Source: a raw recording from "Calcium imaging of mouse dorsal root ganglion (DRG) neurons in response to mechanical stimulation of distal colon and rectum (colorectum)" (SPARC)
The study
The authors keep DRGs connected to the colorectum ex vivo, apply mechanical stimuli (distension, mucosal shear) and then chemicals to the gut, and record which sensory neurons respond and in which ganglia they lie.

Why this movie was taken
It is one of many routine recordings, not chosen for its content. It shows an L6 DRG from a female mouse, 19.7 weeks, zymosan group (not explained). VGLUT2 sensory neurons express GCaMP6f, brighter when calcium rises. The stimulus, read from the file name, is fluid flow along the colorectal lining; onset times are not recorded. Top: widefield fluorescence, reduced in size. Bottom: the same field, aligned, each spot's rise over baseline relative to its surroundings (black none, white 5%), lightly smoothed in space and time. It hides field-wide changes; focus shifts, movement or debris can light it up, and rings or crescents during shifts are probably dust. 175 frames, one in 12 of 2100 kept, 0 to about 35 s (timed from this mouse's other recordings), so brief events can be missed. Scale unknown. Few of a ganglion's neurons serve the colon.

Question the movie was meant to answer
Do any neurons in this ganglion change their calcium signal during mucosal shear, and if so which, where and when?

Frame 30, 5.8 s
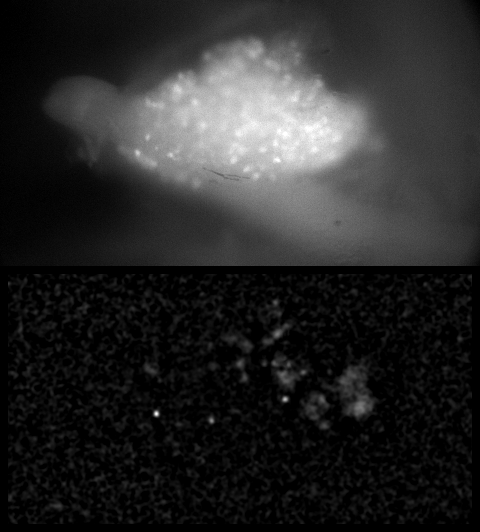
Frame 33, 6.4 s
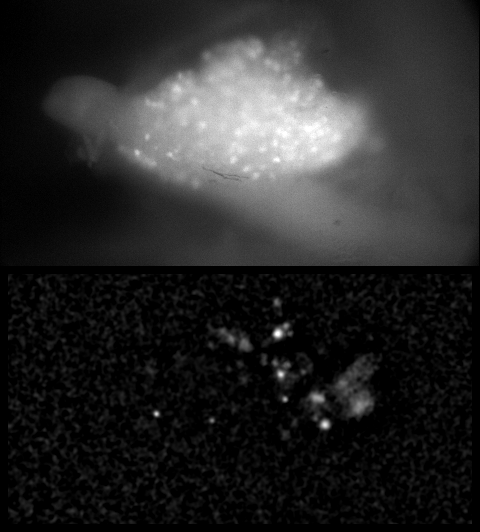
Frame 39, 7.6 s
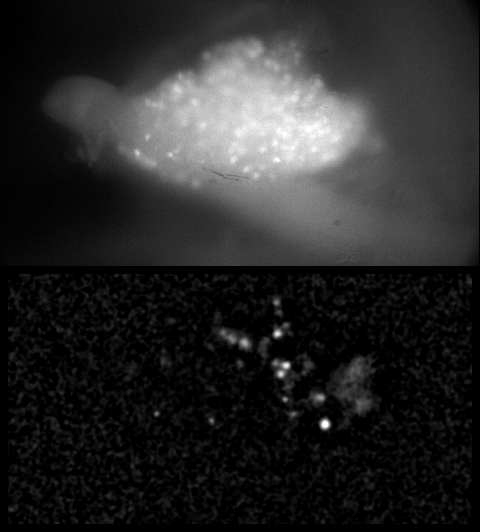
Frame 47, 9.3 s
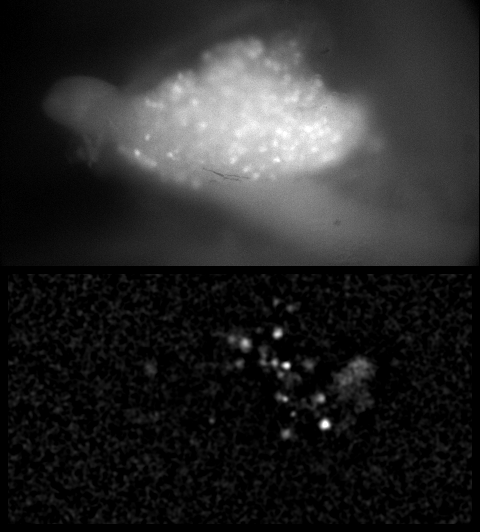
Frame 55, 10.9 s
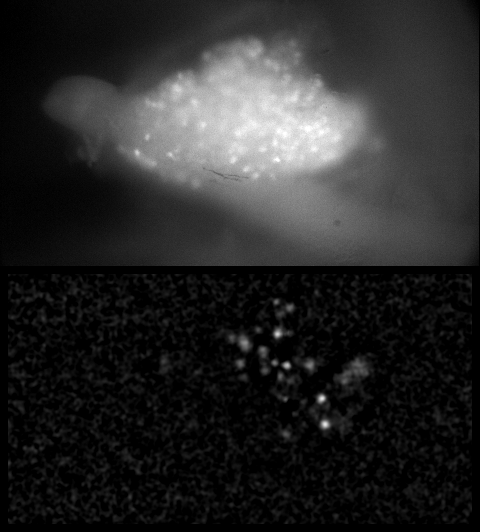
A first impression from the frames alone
A regional block of sensory neurons responds together while the stump half stays almost silent. Seen: more than a dozen signals start within about half a second of 5.6 s, confined to the far-end and upper territory. Earlier measurements gave about 4% at the far end, 2% in the upper part and under 0.5% at the stump end. Known: only a few neurons of an L6 ganglion are expected to serve the colon, and organ afferents are often thought to be scattered. Inference: either colorectal afferents cluster here, or a broad stimulus (pressure, nerve tug) recruited neurons serving more than the colorectal lining. The small jolt at 5.4 s keeps traction possible. A larger jolt at 11.5 s gave no regional rise.

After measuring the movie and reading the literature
Gut flow activates one part of a ganglion
When fluid flow probably began in the attached gut, about a dozen spots and a hazy glow brightened in one part of this sensory ganglion while the part near the stump stayed nearly unchanged, and the same part brightened most in three other recordings of this one ganglion.

Three tests that the biology needs cannot be run: a tracer, a flow log and a sham tug. What follows concerns one ganglion; the other two ganglia opened, from other mice, show no such rise.

At about 5.6 s one side of this L6 ganglion brightens. The far end rises 3.8%, the lower right 2.9%, the upper part 2.0%, the centre 1.1%, and the half by the stump 0.1%. Most responding tissue reaches half its peak within frames 30-32. Of 22 spots with a local rise of at least 1%, 21 lie outside the stump part, and at 1.5% 13 of 13 do; but 12 spots fall by at least 1% in the same window, and comparison windows hold 2-7 rises, so some are not cells. About a dozen start within 0.8 s. Synthetic responders are recovered equally on both sides, so in-focus cells would not have been missed. The far end itself is haze and cannot be counted.

The territory repeats. In the second shear trial 10 of 10 spots lie outside the stump part, and smoothed maps correlate 0.79 with that trial and 0.84 and 0.82 with distension. The far end rises in all 8 distension steps and the stump half in none. Individual cells repeat poorly: with neighbours subtracted, 2 of 13 spots respond in the second shear trial, and 11 and 5 of 13 in distension. Distension maps also hold spots in the stump part, mixed with motion.

Is it movement? Motion marks the onset, but the larger step at frame 58 raised 0 of 13 spots, and the signal fades while the tissue stays put. Another mouse's L6 shows a graded darkening through its apparent flow, so regional gradients alone are not calcium. The unaligned data show the same rise; frame skipping and resizing could not create it, though widefield blur makes the haze ambiguous.

I favour gut-driven neurons grouped in one part of this ganglion, at about 70%. That the cells are colorectal, that flow rather than pressure drives them, and that they adapt, is untested.

The nearest paper opened, from the same laboratory, mapped 718 L6 neurons: high-threshold stretch neurons cluster caudally, shear-sensitive classes are widespread. The dataset's paper assigns neurons to ganglia, and I found no map within one. What remains new is small: shear and stretch sharing a territory in one ganglion of unknown orientation. Pooled maps can hide such clustering, so it is mainly a prompt to map each animal separately.

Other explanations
(a) Optical or motion artefact (focus, tilt, shading), about 8% as main cause. For: steps of about 0.5 px at onset; 12 local falls beside 22 rises; the other mouse's L6 shows a position-graded 0 to -3% loss through its apparent flow, so gradients can be mechanical. Against: soma-sized spots, a decay while position holds; the larger step at frame 58 (0.71 px) gave -0.07 to -0.17% in ganglion regions and 0 of 13 spots. The maps after frame 58 correlate -0.72 with the response, as expected if the response is then decaying.
(b) Traction on the nerve exciting neurons that serve other targets, about 15%. For: motion coincides with onset in both shear trials. Against: frame 58 gave no rise; distension responses last through each plateau. Sham tug not available.
(c) Viewing geometry: stump-half responders may lie deep and unseen. Synthetic responders show equal detection only for in-focus cells; the second layer shows the same territory. Could add to any of the above.
(d) Lamp change or bleaching: rejected; stump half and stump bulb change about 0.1%.
(e) Far-end haze from axons or scattered light of a few bright cells: open; affects the count, not the territory.
(f) Flow also stretches the tube, so pressure and not shear drives it: open; all 13 spots lie where distension also raises the signal, haze included.

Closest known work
Nearest: PMC6513768 (Guo 2019, same laboratory; opened). Same: ex vivo mouse colorectum-DRG, VGLUT2/GCaMP6f, distension and shear, positions of 718 L6 afferents on a 60-square grid; high-threshold muscular afferents cluster in caudal L6. Differs: mucosal, muscular-mucosal and low-threshold classes, pooled over mice, are widespread. Its introduction cites La 2011 and 2016 (not opened) for colorectal neurons spread without clustering.
What is left as new: only that in one ganglion the shear-evoked signal keeps to the part also driven by distension. Orientation here is unknown, so "caudal" cannot be compared.
PMC7991386 (opened): same method, counts per ganglion, no within-ganglion map found.
PMC11263295 (proximal and distal colon tracing; opening of abstract only, not opened): within-ganglion position not checked.

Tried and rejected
Scoring only resting-bright somata found just 4 with a local rise over 1%, no more than one control window, and 12 with a fall; many responders are dim at rest, so I used difference-map spots, which are selected by response. At a 0.5% threshold 48 spots appear, but 22-27 in control windows and 34 after frame 58, so that count is not used. Processing: kept frames are one in 12 and the panel is reduced and 8-bit; skipping frames can hide brief events and blur order but cannot make a rise lasting dozens of kept frames on one side. The derived panel (neighbourhood subtraction, smoothing) was not used for measurement, and the rise is present unaligned. Widefield imaging projects depth, so haze and depth bias could come from it. Local contrast rose 3.9% and 2.2% in responding regions and fell 0.7% in the stump half (sd 0.6-0.7); bright cells raise contrast too, so focus is not excluded by this alone. Back-and-forth steps after frame 155 are probably registration locking. No wave is claimed: the far-end lead is about one kept frame.

